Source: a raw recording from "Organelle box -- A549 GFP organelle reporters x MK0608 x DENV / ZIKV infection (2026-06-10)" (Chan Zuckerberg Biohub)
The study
Live A549 human lung adenocarcinoma cells carry one GFP organelle marker and one mCherry virus reporter. Wells combine the antiviral MK-0608, described as blocking viral genome replication, or its solvent DMSO, with infection or no infection.

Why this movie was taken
It is one field of many, from the uninfected, MK-0608 (30 uM) arm; with this marker there are also uninfected DMSO wells and dengue-infected wells with either treatment. Top left: GFP-TOMM20, mitochondrial outer membrane. Top right: label-free phase, one plane. Bottom left: mCherry pAL40, a dengue infection sensor; from general knowledge, such sensors sit in the endoplasmic reticulum and enter the nucleus once the viral protease cuts them. Bottom right: merge, GFP green, mCherry magenta. Four frames, at 0, 6, 12 and 18 h after the first; 0.352 µm per pixel; spinning-disk confocal. GFP is a maximum projection that may miss part of the cells' depth. Fluorescence is shown at gamma 0.7 and fixed contrast; the brightest parts can saturate. Bleaching, drift and focus are uncorrected, and cells can move, divide or detach unseen between frames.

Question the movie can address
In uninfected cells given MK-0608, do the mitochondria, the sensor's location and brightness, or the cell layer change over 18 h, and how?

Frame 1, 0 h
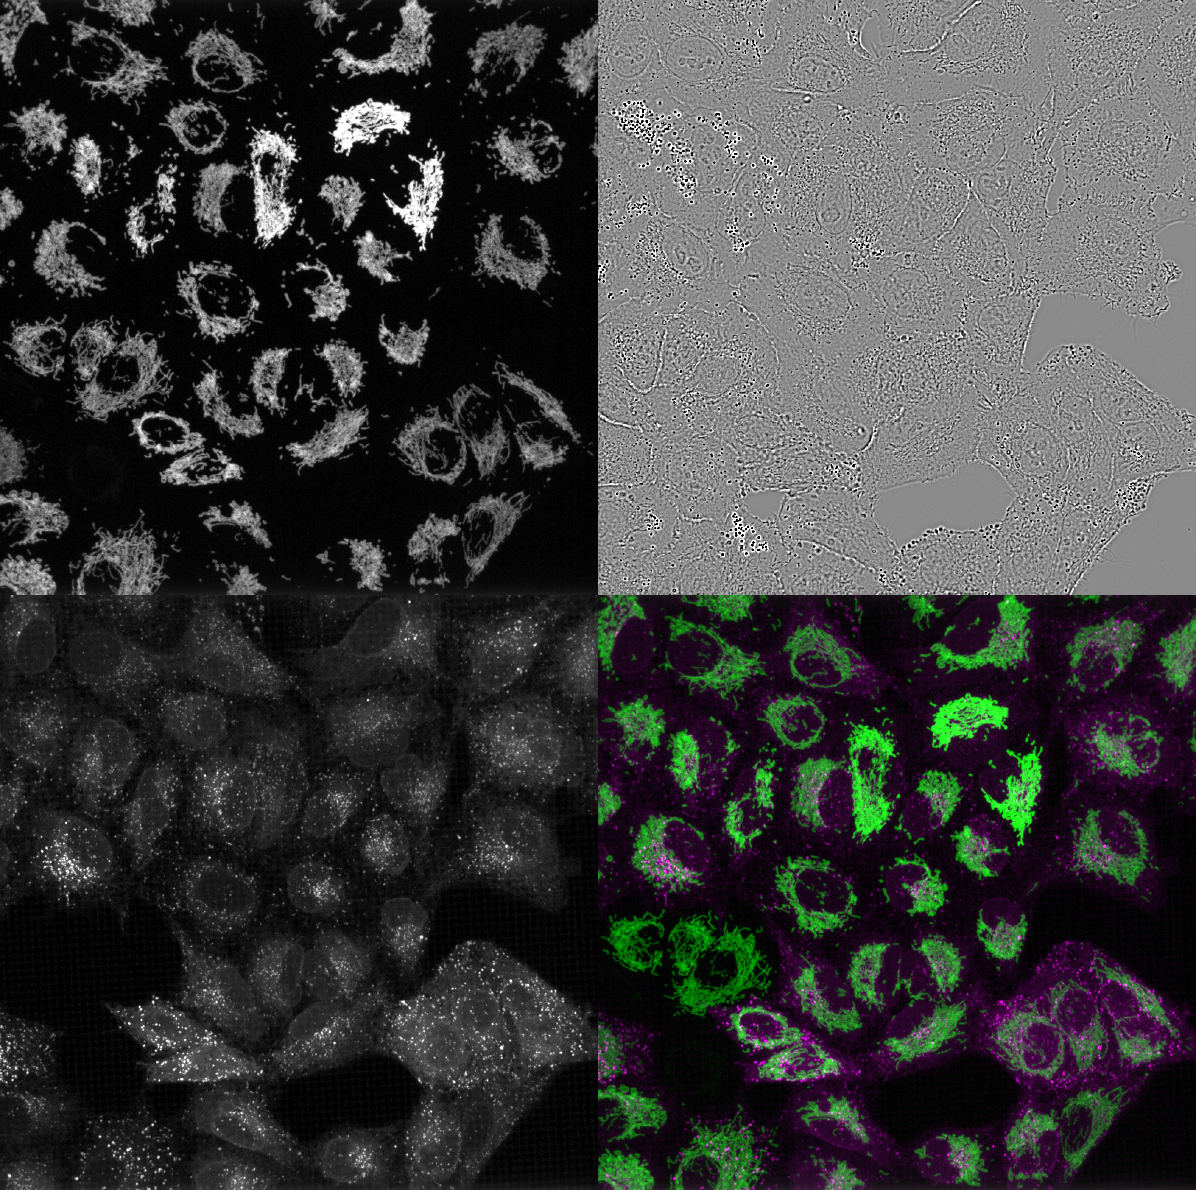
These A549 cells are an epithelial cancer line growing as a spread, nearly continuous layer, with cell-free gaps at some margins. TOMM20 is part of the import machinery on the mitochondrial outer membrane, so GFP outlines a network normally remodelled by fusion, fission and transport along microtubules. The sensor is normally held at the endoplasmic reticulum until dengue protease releases its mCherry to the nucleus. With no virus here, this arm tests what MK-0608 does to the host alone. It is a nucleoside analogue aimed at viral RNA synthesis, and some related compounds can also be used by mitochondrial RNA polymerase, which makes mitochondria a sensible place to look for side effects.

At the first frame the mitochondria look healthy: most cells hold dense, threadlike networks around or capping the nucleus, with short separate pieces farther out. GFP differs severalfold between cells, probably through expression. The sensor gives a dim cytoplasmic haze, faint nuclear rims and many puncta, often clustered beside the nucleus, perhaps lysosomal or aggregated mCherry. No nucleus stands out strongly, consistent with uncleaved sensor. A few cells have GFP-labelled mitochondria but almost no sensor, so they could not report cleavage. Refractile granules, possibly lipid droplets or vacuoles, crowd some cells. Prior drug exposure is not stated, so this is not necessarily an untreated baseline.

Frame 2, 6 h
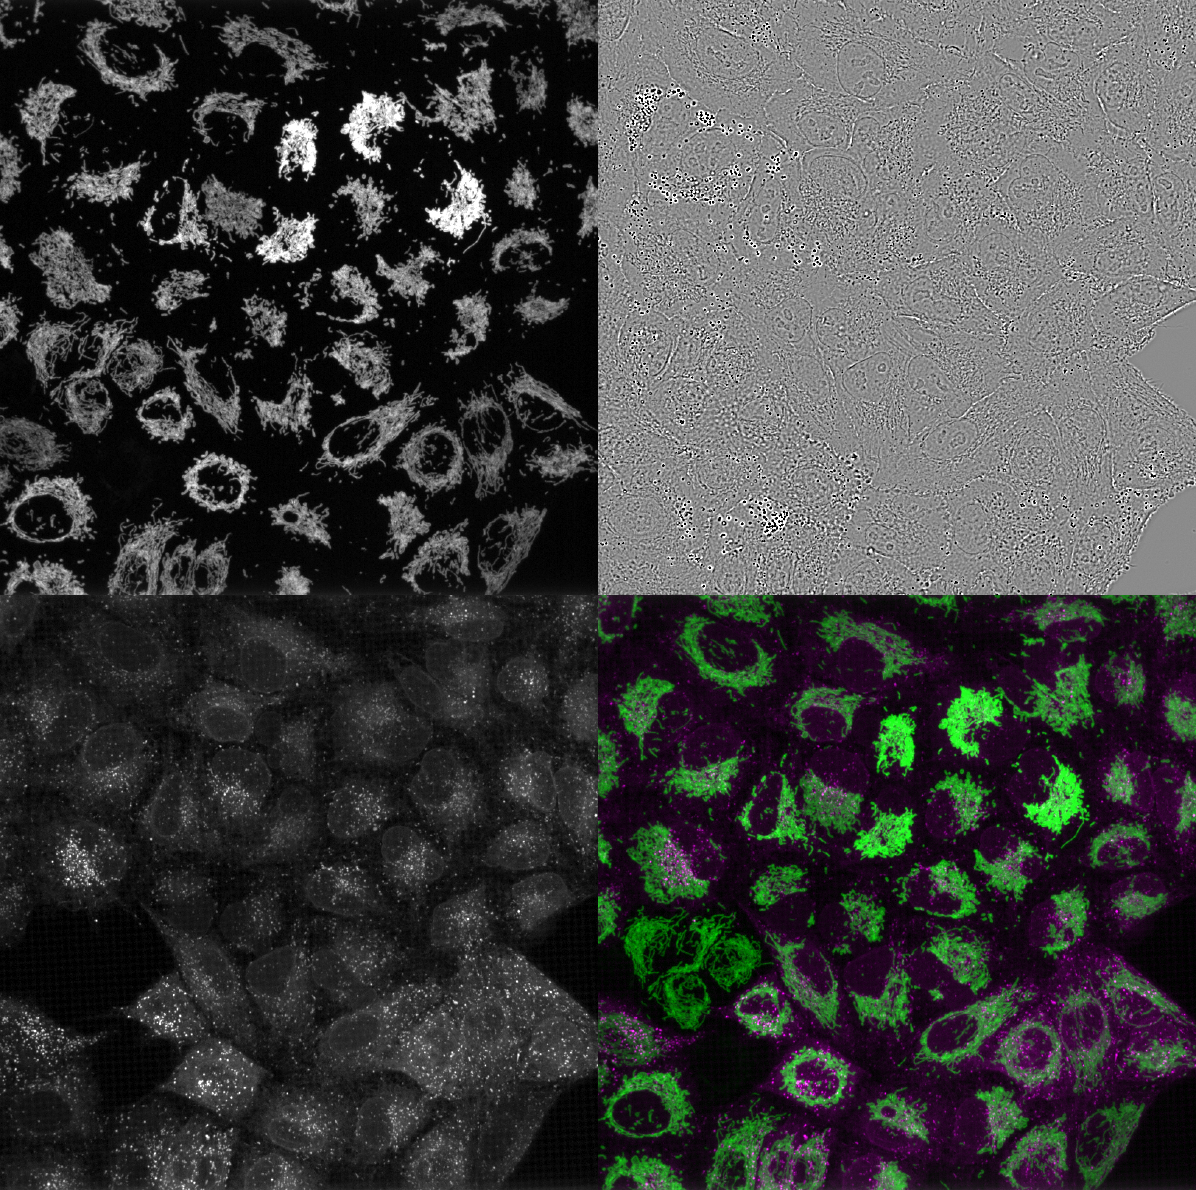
The cells are still moving, spreading and probably dividing under MK-0608. They have closed the enclosed gap low in the layer and filled about two-thirds of the larger one at its margin. Epithelial cells usually do this by pushing actin-driven lamellipodia into free space, though the protrusions themselves cannot be followed at 6 h spacing. Cell number seems to rise too: the brightest GFP cells go from three to four, with two compact cells where one elongated cell lay, and the sensor-poor cluster goes from three to four. Two adjacent sensor-rich cells have moved apart.

The mitochondria have been rearranged but still form threadlike networks. Some now ring the nucleus and others are compact caps, probably reflecting changes in cell shape and crowding; there is no layer-wide fragmentation or swelling. The sensor remains cytoplasmic and punctate, with no new strongly labelled nuclei, as expected without viral protease. Its brightest puncta have already lost about a fifth of their intensity while the diffuse cytoplasmic haze holds steady, so the loss is not a uniform fading of the sensor. Granule-rich cells persist. Without the DMSO wells, a subtle slowing of growth by the drug cannot be excluded.

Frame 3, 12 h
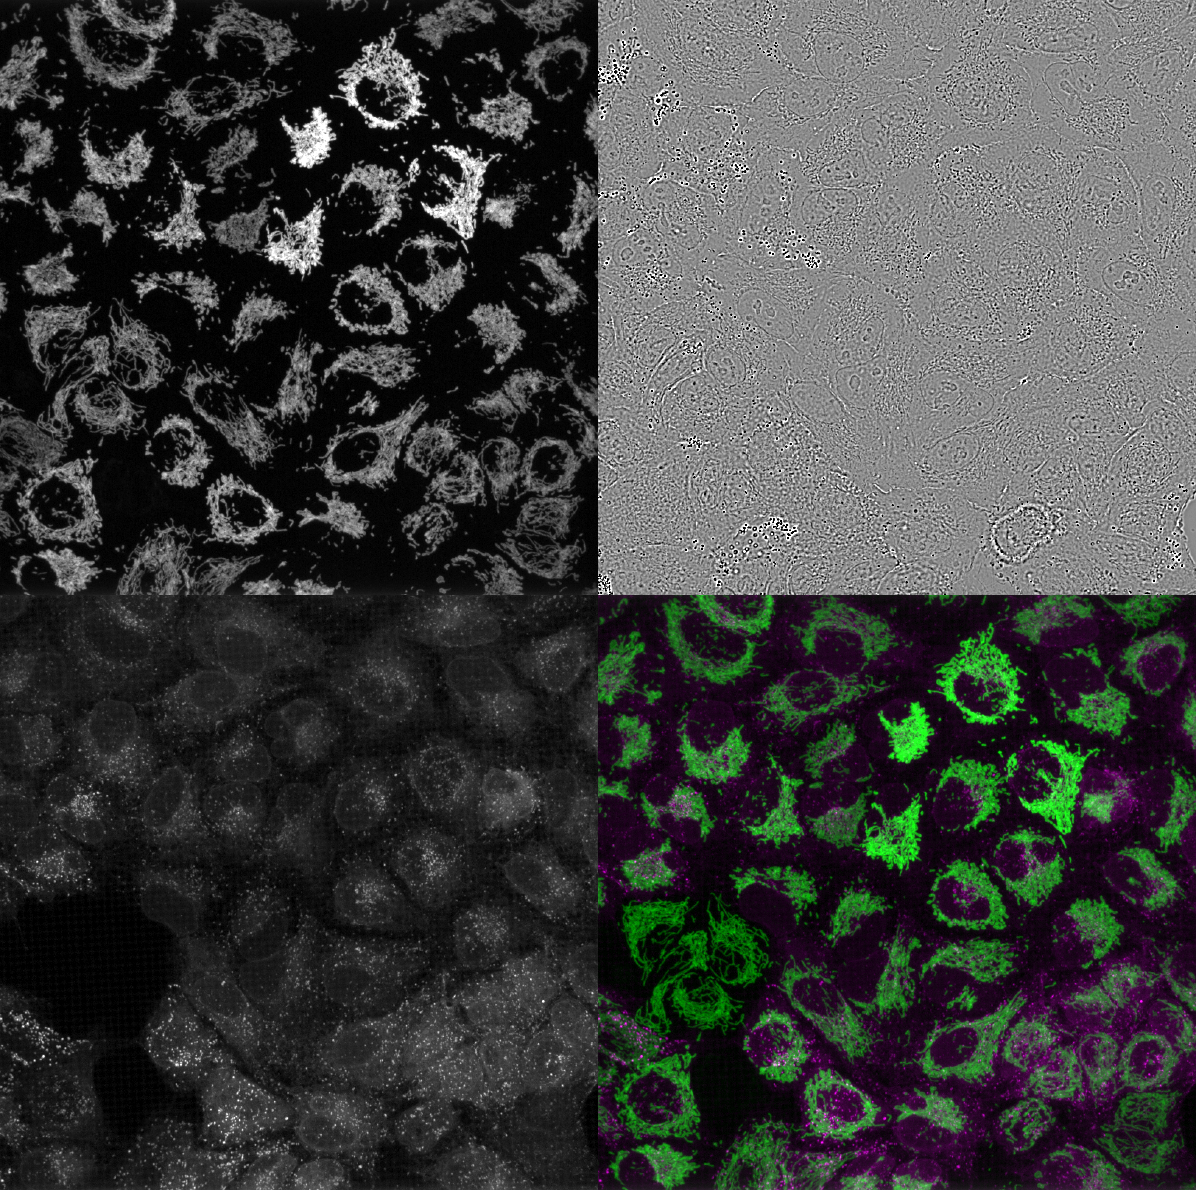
The layer keeps expanding and packing under MK-0608. Cells have now closed nearly all of the free margin left at 6 h, and beside it several small cells lie close together, two adjacent pairs among them, where fewer, larger ones sat. These are probably daughters of recent divisions, though inward migration could contribute. One cell there has a sharply refractile outline, perhaps rounding for division or squeezed by neighbours; its mitochondria remain threadlike, which gives no clear sign of death.

The brightest GFP cells remain four, but in several the compact mitochondrial mass has opened, one into a ring round the nucleus. This fits cells flattening, which also makes short rods easier to resolve. The sensor-poor cluster keeps long threads, so there is still no layer-wide fragmentation.

The sensor stays cytoplasmic, without strongly labelled nuclei. Its brightest puncta have dimmed further, to about six-tenths of their starting intensity, while the diffuse haze has fallen by less than a tenth. Uniform bleaching would dim both, so turnover or redistribution of the punctate pool, focus, or bleaching of puncta that are not replenished fit better. Granule-rich patches have shifted as their cells moved, with little overall loss.

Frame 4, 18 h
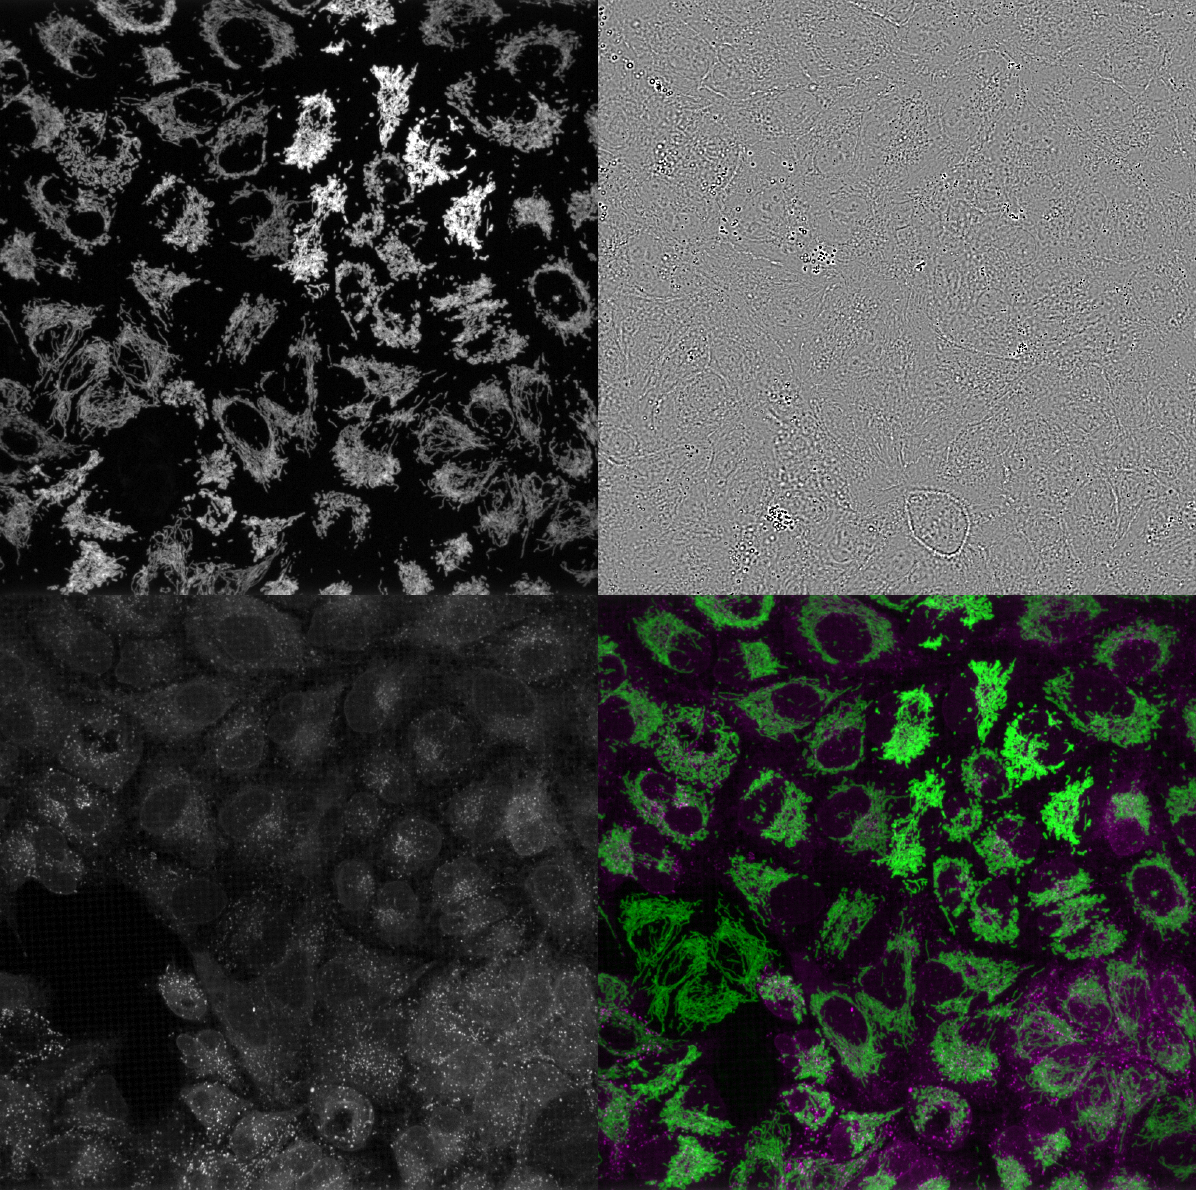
The cells go on multiplying and packing together, so MK-0608 has not halted growth in this field. The last free margin is gone. Beside the sensor-poor cluster, four small cells with compact mitochondria lie where two cells with mitochondrial rings sat, most simply because both divided. Small cells also stand in neighbouring pairs in the middle of the layer, where single larger cells were, and where the refractile cell lay at 12 h. At least one very bright network has probably been shared between two daughters, though another bright cell at the field edge may have migrated in.

Two cells are probably in mitosis now. In each, the sensor is excluded from a compact dark centre and no nuclear rim encloses it, whereas interphase nuclei are nearly as bright as their cytoplasm. One holds an irregular dark bar, like a chromosome plate, with short mitochondria scattered around it; the other is rounded and sharply outlined. This fits the membrane-free zone around a mitotic spindle [PMC10336565], though a vacuole cannot be ruled out for the rounded cell.

Mitochondria look short and plump in several small cells as well, while the sensor-poor cluster and many sensor-rich cells keep long threads. Mitochondria fragment for mitosis and begin to re-fuse as it ends [PMC8595210], so recent division is the simplest reading, with mild stress the alternative; it is not a layer-wide collapse.

The sensor has not accumulated in any nucleus. Its puncta are dimmer still, at about half their starting intensity, with the haze nearly unchanged. Granule patches look sparser, but nuclear outlines have faded with them across the whole phase image, so a shifted focal plane explains this better than granule loss.

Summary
These A549 cells kept building an epithelial layer under MK-0608. At 0 h they spread around several cell-free gaps, with TOMM20 marking threadlike mitochondrial networks around or beside nuclei. The uncleaved sensor lay in cytoplasm, faint nuclear rims and puncta. By 6 h the cells had closed the enclosed gap and filled about two-thirds of the larger marginal one, probably by crawling and dividing. By 12 h only a sliver of free margin remained, and small cells, probably new daughters, were packed beside it. By 18 h the field was covered, four small sensor-rich cells stood where two had been, and two cells looked mitotic, with sensor excluded from a compact centre that had no nuclear rim. Counted by eye, the field went from roughly 50 cells to roughly 75, some of which may have moved in.

Mitochondria shifted among caps, rings and spread threads as cells changed shape. Short, plump forms appeared by 18 h in several small cells and around one probable chromosome plate, while neighbours kept long threads. Without viral protease the sensor would be expected to stay intact, and it accumulated in no nucleus. Its brightest puncta dimmed from 6 h onward, to about half by 18 h, while the diffuse haze barely changed.

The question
The movie answers this partly. The cell layer clearly changed: gaps closed, nearly all by 12 h, and cells packed closer by 18 h, so the drug did not stop spreading or, very probably, division. Mitochondria were rearranged in every frame, but no layer-wide fragmentation, swelling or loss appeared, and networks in two uninfected DMSO fields were no longer or more threadlike; the short forms at 18 h are local and fit recent division. The sensor stayed out of nuclei in all four frames, unlike an infected DMSO field, where most nuclei became bright. Puncta dimmed in DMSO too, but less: to about 0.73 of the start in two fields, against 0.52 to 0.61 in three fields of this well, while the haze rose by about a fifth under DMSO and stayed within a tenth of its start here. With one well per treatment, this may be a well or focus effect rather than the drug. Those DMSO fields began without comparable gaps, so they cannot show whether closure or growth was slowed. Outer-membrane shape also says nothing about mitochondrial transcription or respiration.

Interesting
1. Two neighbouring sensor-rich cells at 0 h, perhaps sisters, separated by 6 h and seem to have given four small cells between 12 and 18 h. Sisters may share cycle timing, and the cycle would be running under the drug. Moderately sure of the divisions, less of the kinship. Test: image every 10 minutes with a nuclear marker, with and without drug.

2. A sensor-poor patch persists in all frames beside a cell with almost neither label, which looks like a gap in fluorescence although phase shows the layer is covered there. Very bright TOMM20 cells increase from three to about six. Expression levels may be inherited within clones, some of which silence or lack the sensor; these would be blind spots in infected wells. Persistence is clear, the cause a guess. Test: sort and reculture these cells; measure sensor DNA and RNA.

3. Sensor puncta dim while the haze does not. If the puncta are old mCherry in lysosomes, they may be bleached, cleared or shared among daughters faster than they are refilled; the weaker dimming under DMSO hints at a well or drug difference. Low confidence. Test: a lysosome dye, z-stacks and an imaged-once control in several wells per treatment. The sparser refractile granules at 18 h are not evidence of loss, because the phase plane shifted then.

